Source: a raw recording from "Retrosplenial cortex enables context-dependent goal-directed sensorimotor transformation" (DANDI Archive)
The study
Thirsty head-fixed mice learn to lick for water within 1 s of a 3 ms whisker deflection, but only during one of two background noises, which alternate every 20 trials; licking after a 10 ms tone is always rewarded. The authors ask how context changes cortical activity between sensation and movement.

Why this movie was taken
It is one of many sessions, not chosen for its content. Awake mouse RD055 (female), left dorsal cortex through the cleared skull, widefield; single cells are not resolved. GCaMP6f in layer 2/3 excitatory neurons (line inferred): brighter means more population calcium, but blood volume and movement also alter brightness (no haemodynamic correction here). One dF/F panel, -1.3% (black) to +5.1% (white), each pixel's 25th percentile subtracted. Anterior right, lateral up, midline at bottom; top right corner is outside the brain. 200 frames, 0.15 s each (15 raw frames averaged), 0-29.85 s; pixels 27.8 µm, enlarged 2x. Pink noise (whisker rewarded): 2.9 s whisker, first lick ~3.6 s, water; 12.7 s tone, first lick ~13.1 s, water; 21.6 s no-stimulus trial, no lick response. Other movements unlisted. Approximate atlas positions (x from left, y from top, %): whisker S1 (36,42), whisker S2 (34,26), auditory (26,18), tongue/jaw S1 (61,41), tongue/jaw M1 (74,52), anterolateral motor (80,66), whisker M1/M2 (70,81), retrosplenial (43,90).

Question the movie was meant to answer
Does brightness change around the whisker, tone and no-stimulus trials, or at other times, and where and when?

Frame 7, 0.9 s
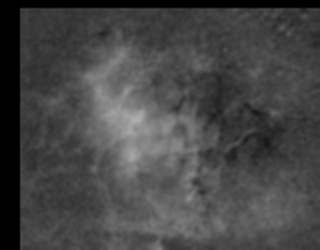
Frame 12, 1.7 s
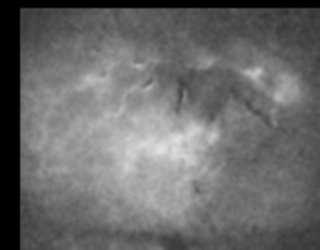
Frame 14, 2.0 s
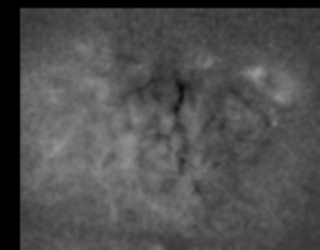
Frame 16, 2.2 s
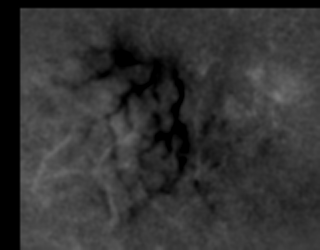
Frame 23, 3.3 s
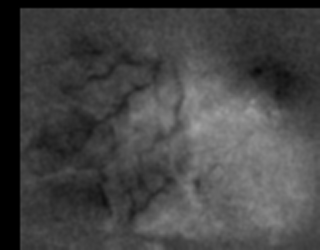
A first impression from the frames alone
Undriven whisker-cortex episodes recur roughly every 7 s. Seen: five whisker S1 rises without a listed deflection fall near 0.9, 7.4, 14.4-14.7, 21.1-22.2 and 28.5 s, so the gaps are about 6.5-7.2 s. The listed trials (2.9, 12.7, 21.6 s) have a different spacing. Inference: a slow arousal or whisking-bout cycle could gate barrel cortex regardless of the task. Caveat: this is a post hoc grouping of five events, and other whisker-cortex rises (12.4, 15.9, 18.5, 29.6 s) do not fit the series.

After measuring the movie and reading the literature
Whisker-cortex rises are real; seven-second beat unproven
The mouse's whisker cortex brightens several times without a whisker deflection, but a seven-second beat is not established: one 30-second clip hints at it when five rises are singled out, tests of the whole trace do not show it, and the same mouse's other session lacks it.

First, what could not be tested: the claim needs a full-session autocorrelation aligned with whisker and pupil video and corrected for blood. None of these was available. The tests that could be run mostly came out against it.

Whisker cortex does light up without a listed deflection. S1 rises at 5 of 5 quoted times, by 1.25 to 3.9%; the largest, at 21.9 s, is centred on barrel cortex. The gaps are 6.45-7.35 s. But the first member is a shoulder on a rise peaking at 1.65 s, and the other four are 4 of 15 detected peaks. Two skipped peaks, at 18.6 and 19.65 s, are taller than four of the five members. Shuffling the real gaps of all peaks gives an equally even five-event series in 77-97% of cases.

Tests without event picking agree. Raw autocorrelation at 6-8 s is 0.01 (p=0.71); after removing the cortex-wide signal it is 0.18 (p=0.155); spectral power is ordinary. This test finds injected trains in 88% of runs at 2% amplitude, only 39% at 1%. Folding was also negative but proved insensitive.

Some results favour the reader. At all five times S1 is among the most strongly rising pixels, unlike at seven other rises. A rule for such focal rises, written afterwards, finds the five plus one more at 18.3 s. Uniform random times would give six events so even a series in under 1% of draws, though shuffling their own gaps gives 40%; over 50 variants of the rule, five keep a spread within 0.9 s and none yields the five alone. Using the reader's nine rises, chance is 1-2% (uniform) or 7-9% (shuffled). The five maps correlate weakly (r 0.27) but above 86% of all five-peak sets. The grouping is therefore not arbitrary, but it remains post hoc over four cycles.

It does not repeat: 0 of 5 other movies, including this mouse's other session, show it in raw S1, and that session gives no such series in 50 rule variants. One residual trace (RD049) has uncorrected p=0.03 at 6.15 s. Peaks outside trial windows occur in 4 of 4 other GCaMP movies and in the GFP control (7 of 10), so blood or movement can make them too.

Seen: irregular, partly S1-focal rises in one clip. Untested: their cause; spontaneous whisking is an inference from PMC10860602. The source paper, searched by keyword, reports no such rhythm. Frame averaging cannot create the spacing; a 30 s excerpt can make chance look regular. I conclude ordinary ongoing activity with an undemonstrated beat.

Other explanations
1. True ~7 s arousal or whisking-bout cycle gating barrel cortex: about 6%. For: S1-focal subset, residual bump at 6.75 s (p=0.155). Against: four cycles only, raw autocorrelation 0.01, 0 of 5 other movies, gap shuffle 40%. Arousal and whisking untested.
2. Vasomotion/blood near 0.1-0.15 Hz producing the spacing: about 4%. For: dark branching vessels at 2.2-2.5 s after the first rise; GFP S1 varies as much (SD 0.79 vs 0.86). Against: GFP S1 follows the global signal (r=0.95), main S1 less (0.64), though RD056 GCaMP also reaches 0.92, so this does not cleanly separate blood from calcium; GFP has at most 1-2 focal S1 rises.
3. Trial pacing: about 2%. Inter-trial interval 6-10 s, here 9.8 and 8.9 s. Two of five members lie within 2 s of a trial start.
4. Brain motion as the shared cause: unlikely. Edge-contrast proxy r=0.16 with S1 (-0.21 residual); raised at 0.9, 1.65, 18.6 s, ordinary (0.069-0.09, median 0.084) at the other four members.

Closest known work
Nearest opened: PMC10860602 (passages): spontaneous whisking changes spike rates in a subset of mouse wS1 neurons and depolarises them. Same area and undriven activity; electrophysiology with whisker tracking, no 7 s cycle in the passages read. What is left as new would be only the 7 s spacing, which is not demonstrated.
PMC10070758 (opened at passages): awake rat prefrontal/hippocampal rhythms near 0.4 Hz locked to events; different species, areas, period.
PMC13313688 (source, opened at passages): spontaneous pre-stimulus correlations, no rhythm.
Not opened, abstracts only: PMC13326863 (spontaneous whisking bouts, twitches and pupil); PMC6510533 (widefield ongoing fluctuations in task mice); PMC11023696 (vasomotion in awake mice).

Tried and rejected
Raw and global-subtracted autocorrelation and spectrum with AR(2) nulls; folding (found insensitive and slightly miscalibrated, discounted); five-event series search under gap shuffles and uniform times; a focal-rise rule with 50 variants; injection of 7 s trains; event-map comparison against all five-peak sets; motion proxy; duplicate frames (none); five other movies. An earlier comparison of the shuffles with a 0.9 s spread (66%) was too kind to the series, since the 15 peaks themselves only reach 1.35 s. Not runnable: whisker/pupil alignment, haemodynamic correction, full-session autocorrelation.
Averaging and excerpting: 15-frame averaging (0.15 s) cannot create a 7 s spacing, but blurs onsets and can merge events. The 30 s excerpt allows about four cycles and can make chance spacing look regular. Per-pixel 25th-percentile subtraction shifts level only, not timing.

